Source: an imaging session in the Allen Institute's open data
# A soloist neuron in motor cortex earns the water while the tissue around it tracks movement

Most cells near the surface of this mouse's motor cortex brightened and dimmed together, in step with small shifts of the brain that signal movement. A few kept out of the chorus, and one of those was given control of a water spout. It brought the water on 81 of 88 trials without becoming measurably more active. The change came around it. Past the middle of the task the mouse stopped stirring at the start of each trial, and the surrounding tissue became active later while the chosen neuron carried on. Minutes afterwards, with no trial running, that neuron produced the largest sustained discharge of its recording, 18 seconds long and almost alone.

## The circuit and the experiment

The cells lie 122 micrometres deep in primary motor cortex, in upper layer 2/3. Excitatory neurons in this layer combine input from sensory cortex, frontal cortex and the thalamus. They excite one another and the deeper neurons that send commands out of the cortex. In this seven-month-old male they carried the calcium indicator jGCaMP8s, which brightens when a cell fires. Fifty-one hand-picked cells were imaged 58 times a second. Activity is given here as the percentage rise above a cell's resting brightness, and changes in it as percentage points.

The task is a brain-computer interface. On each trial the spout withdraws and a tone sounds. Whenever one "conditioned" neuron is brighter than a threshold, the spout steps closer, here with a delay of about 0.4 seconds. If it arrives within ten seconds, a lick releases water. A first neuron was dropped after ten trials, during which the image faded badly. The second, the subject of this account, controlled the spout for 14 minutes and again in a short later block. Before and after, laser flashes fired the cells one at a time through a light-gated channel, ChRmine.

Two limits apply throughout. Each cell's signal includes light from the surrounding mesh of axons and dendrites, the neuropil, so a signal common to all cells need not mean that all of them fired. There were also no measurements of pupil or limbs. The brain did shift by a few micrometres between two positions, and it was in the displaced one for 57% of the time but 86% of licks. That displacement stands in for movement or bracing of the body.

## The conditioned neuron stood apart before it was chosen

Large calcium events were sparse. The typical cell rose more than 50 points above the shared signal 2.3 times a minute, and such events lasted about 0.7 seconds. Ten cells supplied 48% of the 2,026 events in the main block, while nine had fewer than one a minute. Beneath these events ran a small signal common to the whole field. Brain displacement predicted 33% of its variance, and the timing of tones and rewards 19%.

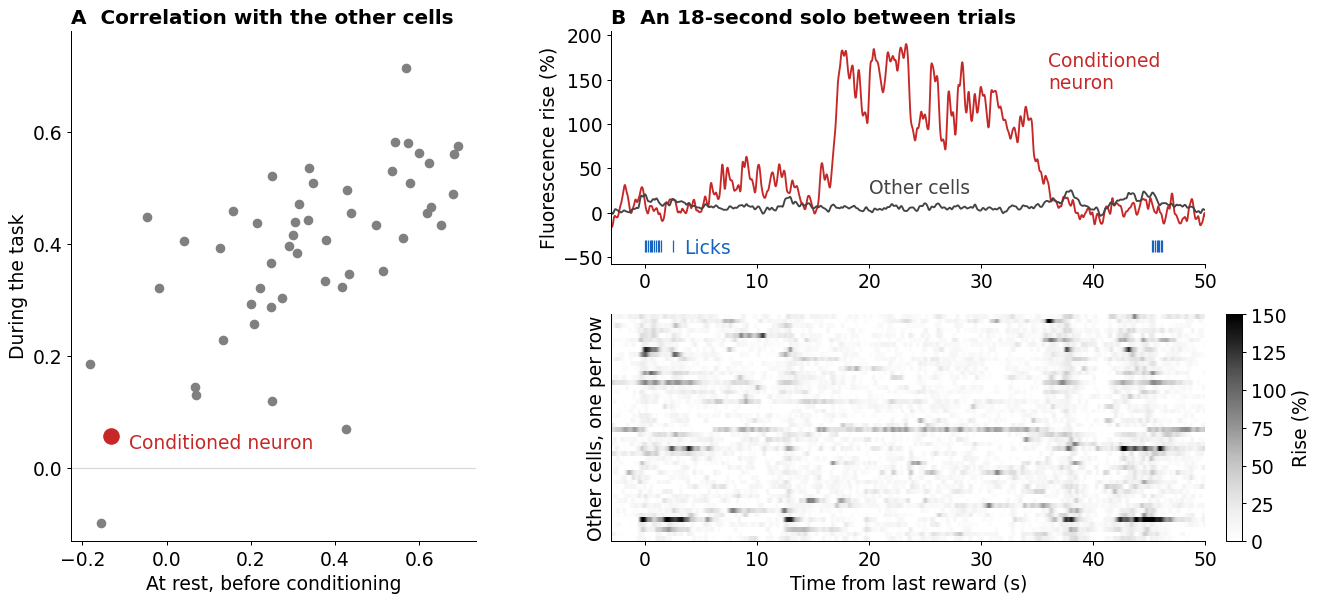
The conditioned neuron barely shared this signal (panel A). During the task its correlation with the other cells was 0.06, second lowest of the 51, against 0.42 for the typical cell. Conditioning did not create this independence. At rest beforehand the value was −0.13, against a typical 0.34. Coupling was a lasting trait across the population, since cells kept much the same rank from rest to task (rank correlation 0.68).

Within trials, 45 of the 51 cells were brighter when the brain was displaced, typically by 6 points. Much of that is probably neuropil, since only 15 reliably produced more large events of their own. The conditioned neuron was 1 point dimmer. Slipping out of focus is unlikely to explain its independence, because it stayed among the five least coupled cells once brain motion was allowed for.

Strongly and weakly coupled neurons are known as choristers and soloists. In rat motor cortex, Kells and colleagues (Nature Communications, 2019) found that the soloists were the cells most closely tied to body movement. Here the chorus followed movement, although neuropil light and the crude measure of movement could account for the difference. The likely mechanism is that this tissue receives a broad input related to movement and arousal, which makes a minority of cells fire strongly. The conditioned neuron may receive little of it, or have it cancelled by inhibition.

## Its longest discharge earned nothing

About three and a half minutes after the main block, during the short later one, the conditioned neuron rose abruptly and stayed more than 60% above rest for 18 seconds (panel B). It averaged 129% and fluctuated throughout, as repeated bursts of spikes would. Its longest such stretch had been about 4 seconds in the main block and 2.3 seconds before conditioning.

The mouse did not lick, and the brain was steady. Of the 48 other cells measurable at the time, 36 were dimmer than in the surrounding seconds. Only one rose substantially, by 34 points, and it was the one cell even less coupled to the chorus during the task. The discharge ended about when the rest of the field woke up.

No water could come of it. A new trial begins only once the conditioned neuron falls below threshold, and in this block the threshold had been set below the cell's resting brightness, so the task was stalled between trials.

Long solos do not require conditioning. Another cell, never given the spout, produced one of 10 seconds while the mouse rested before the task. Cells in this layer can therefore sustain strong activity for many seconds while the sampled network is quiet. A private input from elsewhere could do that, as could a self-sustaining current in the cell, released when inhibition falls during stillness. Both are guesses. Firing the conditioned neuron with light did not latch it on before conditioning. Afterwards one of about a dozen flashes was followed by a new, prolonged discharge, which could be coincidence.

## The field brightens within a tenth of a second of the tone

The field brightened sharply at the tone, reaching half its rise in about 55 milliseconds, a figure that is itself uncertain by about 50. The rise appeared on 72 of 87 trials and was reliable in 40 of the 51 cells, with a typical size of 7 points. Only four cells reliably exceeded the shared rise, the strongest reaching 25 points. The pattern suggests a volley in incoming axons that makes a few cell bodies fire strongly.

Gross movement was not required. On the 32 trials in which the brain stayed in its resting position, the field still rose by 5 points. The tone cannot be separated from the sound and touch of the spout, which began withdrawing 0.18 seconds earlier, or from a small startle.

The soloist also rose, by 11 points within a third of a second, although it was not among those four cells and the rules had required it to be quiet shortly before. The rise was already present in the first 20 trials. The cell averaged 21% while the spout was travelling and sank to 5% during drinking, against 15% when the mouse was idle before conditioning. It was thus somewhat more active when activity paid and quiet when it did not, which may have left little to learn. Its idle activity alone, replayed against the same thresholds, would have earned water on about two thirds of trials.

## Success followed the brightness of the image

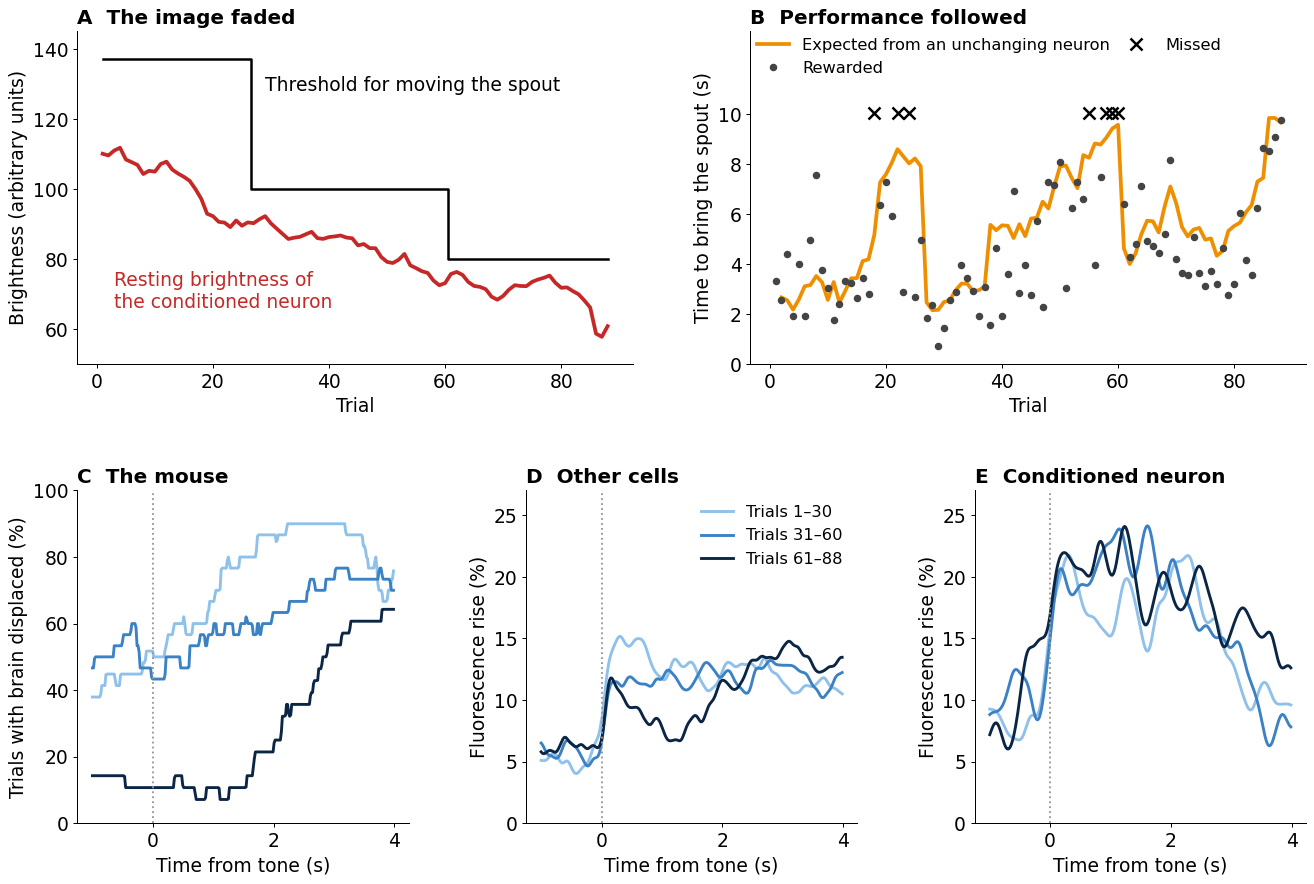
The mouse succeeded on its first 17 trials, faltered, recovered, faltered and recovered again. That looks like learning, but the main cause was optical. The whole image faded by about half during the block, and the conditioned neuron's resting brightness sank away from the threshold (panel A). Brightness returned in the later block, so the cells had not bleached. All seven misses came in two clusters, and each cluster was soon followed by a lowering of the threshold. The experimenter also twice reduced the spout's sensitivity.

An unchanging neuron, built from activity drawn at random from across the block and subjected to the same fading and settings, reproduces these swings (panel B). Its expected trial times correlate with the real ones at 0.70, although it would have missed more than twice as often.

The real neuron showed no dependable growth. In the first two seconds of a trial it averaged 18%, 21% and 21% over successive thirds of the block. The change from first to last third was 3 points, with a 95% margin of 7. Over whole trials it averaged 23%, 22% and 20%.

In the published study of this task, conditioned neurons roughly doubled their activity by trial 40, mainly in the last second before reward (Daie and colleagues, bioRxiv, 2026). This cell showed no growth in that second. Early in the trial it did rise, from 14% in the first ten trials to 23% in trials 31 to 40, but that trend was within chance (p = 0.16) and went no further. Modest early learning remains possible. A plausible reason for so little is that rewards were rarely withheld, and the threshold came down soon after they were.

## The mouse waited longer to stir, and the chorus came in later

The animal's conduct changed much more (panel C). In the first third of the block the brain was displaced for 69% of the two seconds after the tone. In the middle third the figure was 55%, and in the last only about 12%. Most of the fall came around trial 55, as the second cluster of misses began. Late in the block the mouse was at rest before the tone and stayed so until the spout had made eight or nine of its 13 steps. It then stirred about a second before its first lick. Longer trials do not explain the change, which was just as large among slow trials alone.

The other cells changed with it (panel D). Their activity in those two seconds fell from 13% to 9%, with a reliable decline in 24 cells and an increase in none. Nearly all of that decline lay in the shared signal. In late trials the tone evoked a brief response that sagged almost to baseline before the field rose again with the approach of the spout. Trials with more displacement had more shared activity even at the same stage of the block (correlation 0.32). Fading does not account for the decline, since activity around the moment of reward held up, at 15% early and 16% late.

The conditioned neuron kept its response (panel E). Its lead over the field in those two seconds widened from 5 to 12 points, a little over half of it through the field's decline. That trend is only moderately secure (p = 0.03), and eight other cells gained on the field more consistently. Over whole trials the field hardly fell, from 14% to 13%, and the lead did not widen, at 10 points early and 8 late.

The soloist thus came to stand out early in the trial largely because the activity around it was postponed. One guess is that the mouse shed movements that did nothing for this particular cell. Against a deliberate strategy, stillness did not make the cell detectably more active. Waning thirst or arousal would produce the same picture, and this session cannot tell them apart.

## A few cells lead the licks, and water interrupts the field

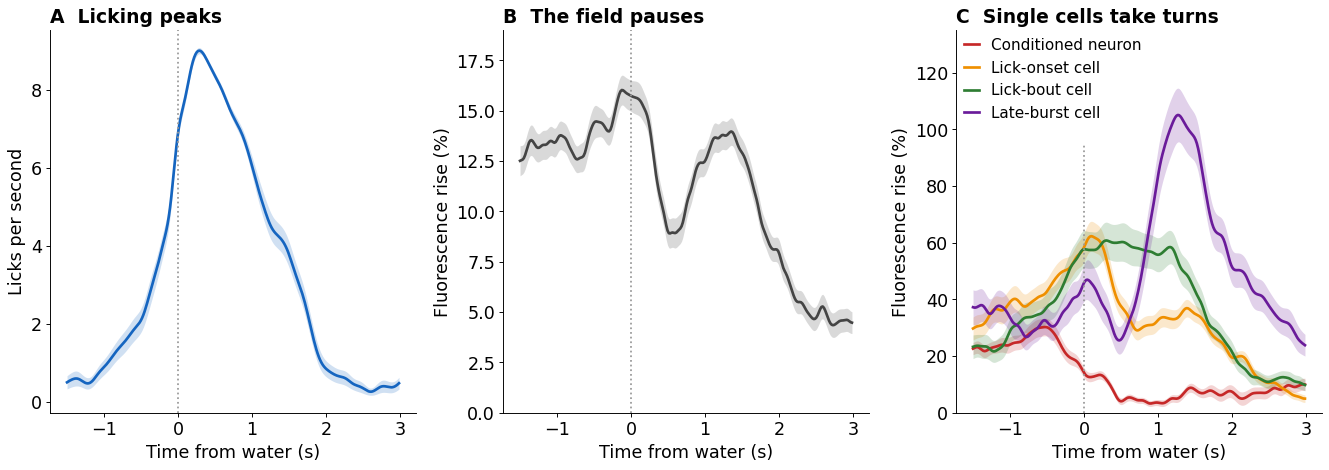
The mouse anticipated the spout, touching it before water was available on 64 of 81 rewarded trials. Four cells rose above the shared signal before bouts of licking, reaching half their peaks roughly 0.1 to 0.6 seconds ahead of the first contact. The tongue and body move before contact, so these cells may accompany the movement rather than prepare it. The conditioned neuron peaked half a second before water, as the delay in the apparatus requires.

Then the field paused. Just after licking reached its fastest, about nine licks a second (panel A), shared activity dropped from 16% to 9%, with its trough 0.6 seconds after water (panel B; shading shows standard errors). The drop occurred on 75 of 81 rewards and was reliable in 42 cells. It kept time with the water, arriving at nearly the same delay whether the mouse had been licking for 0.1 or 0.7 seconds. The spout's arrival, typically 0.07 seconds before the water, could equally be the trigger. Twelve bouts of dry licking showed no comparable drop, and its size was not reliably related to brain motion.

Activity rebounded to 14% at 1.3 seconds, and single cells divided up the sequence (panel C). One peaked at the onset of licking. Another stayed on through the bout, but joined only 36 of the 81 rewarded bouts, and few of the earliest. The mouse licked equally fast with or without it. That cell was more active when the brain was more displaced, so it may follow a posture that accompanied some bouts.

A third cell burst about a second after water on 63 of 81 rewards, and its average peak doubled its brightness. Its timing was unrelated to when licking stopped. It also fired, more weakly, about a second into dry bouts, so it is not a pure reward signal.

This patch of cortex therefore does not simply track the tongue. Rhythmic licking is known to be generated in the brainstem. A reasonable guess is that the cortex is engaged in reaching for the spout, loses drive when steady drinking takes over, and is engaged again as the drop runs out or the mouse readjusts.

## One cell's firing barely moves the others

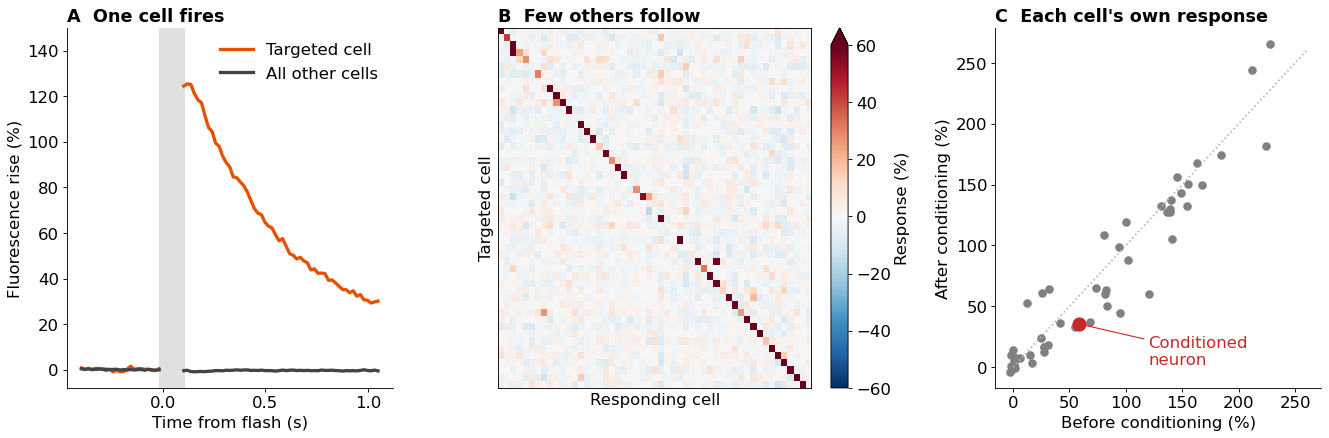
Before conditioning, brief flashes reliably fired 40 of the 50 targeted cells, raising their brightness by a median of 94 points. The response halved in about 0.4 seconds. The other cells hardly changed (panel A; the grey band covers the flash). Their average response was −0.4 points, much the same as the −0.3 after flashes that failed to fire their target. After conditioning, effective and failed flashes again did not differ reliably.

Of 2,000 ordered pairs of cells, only about eight showed a reliable influence (panel B). Three were strong, at 28 to 99 points, worked essentially in one direction and recurred after conditioning. They need not be synapses. In one, the follower responded three times as strongly as the target, which points to stray light reaching a sensitive neighbour. The rest lay near the limit of detection, although four positive effects of 9 to 13 points kept their sign in the second run. Cells that were active together during the task had no extra influence on each other.

No sampled cell reliably drove the conditioned neuron before or after conditioning, and it drove none of them. Nor did it become measurably easier to fire. Its own response to light fell from 58 to 36 points, while the typical cell kept 89% of its response (panel C). That fall is probably a matter of aim. The first four flashes after conditioning still raised it by 68 points, and the response dropped to 15 only after the whole field shifted partway through the run.

These results fit the known weakness of most single synapses between cortical excitatory cells. Calcium imaging misses input that does not cause spikes, and effects of a few points would be lost in the noise. The cells were also drawn from a field a millimetre or more wide, whereas Daie and colleagues found excitation mainly within about 60 micrometres of a target. They did find changes in connectivity after learning, by stimulating ten cells at once and comparing across days. The absence of a detectable new input here does not contradict them.

## What this session suggests

In this one mouse, the tissue responded as a whole to the start of a trial, to movement and to water, yet the sampled cells had almost no measurable hold on one another. The chorus, much of it probably neuropil, may come from common input or from many weak local connections acting together. The conditioned neuron was spontaneously active, rose at the start of trials and largely ignored the movement signal. That combination may explain how it kept delivering water once the animal, and much of the layer around it, waited quietly for the spout.

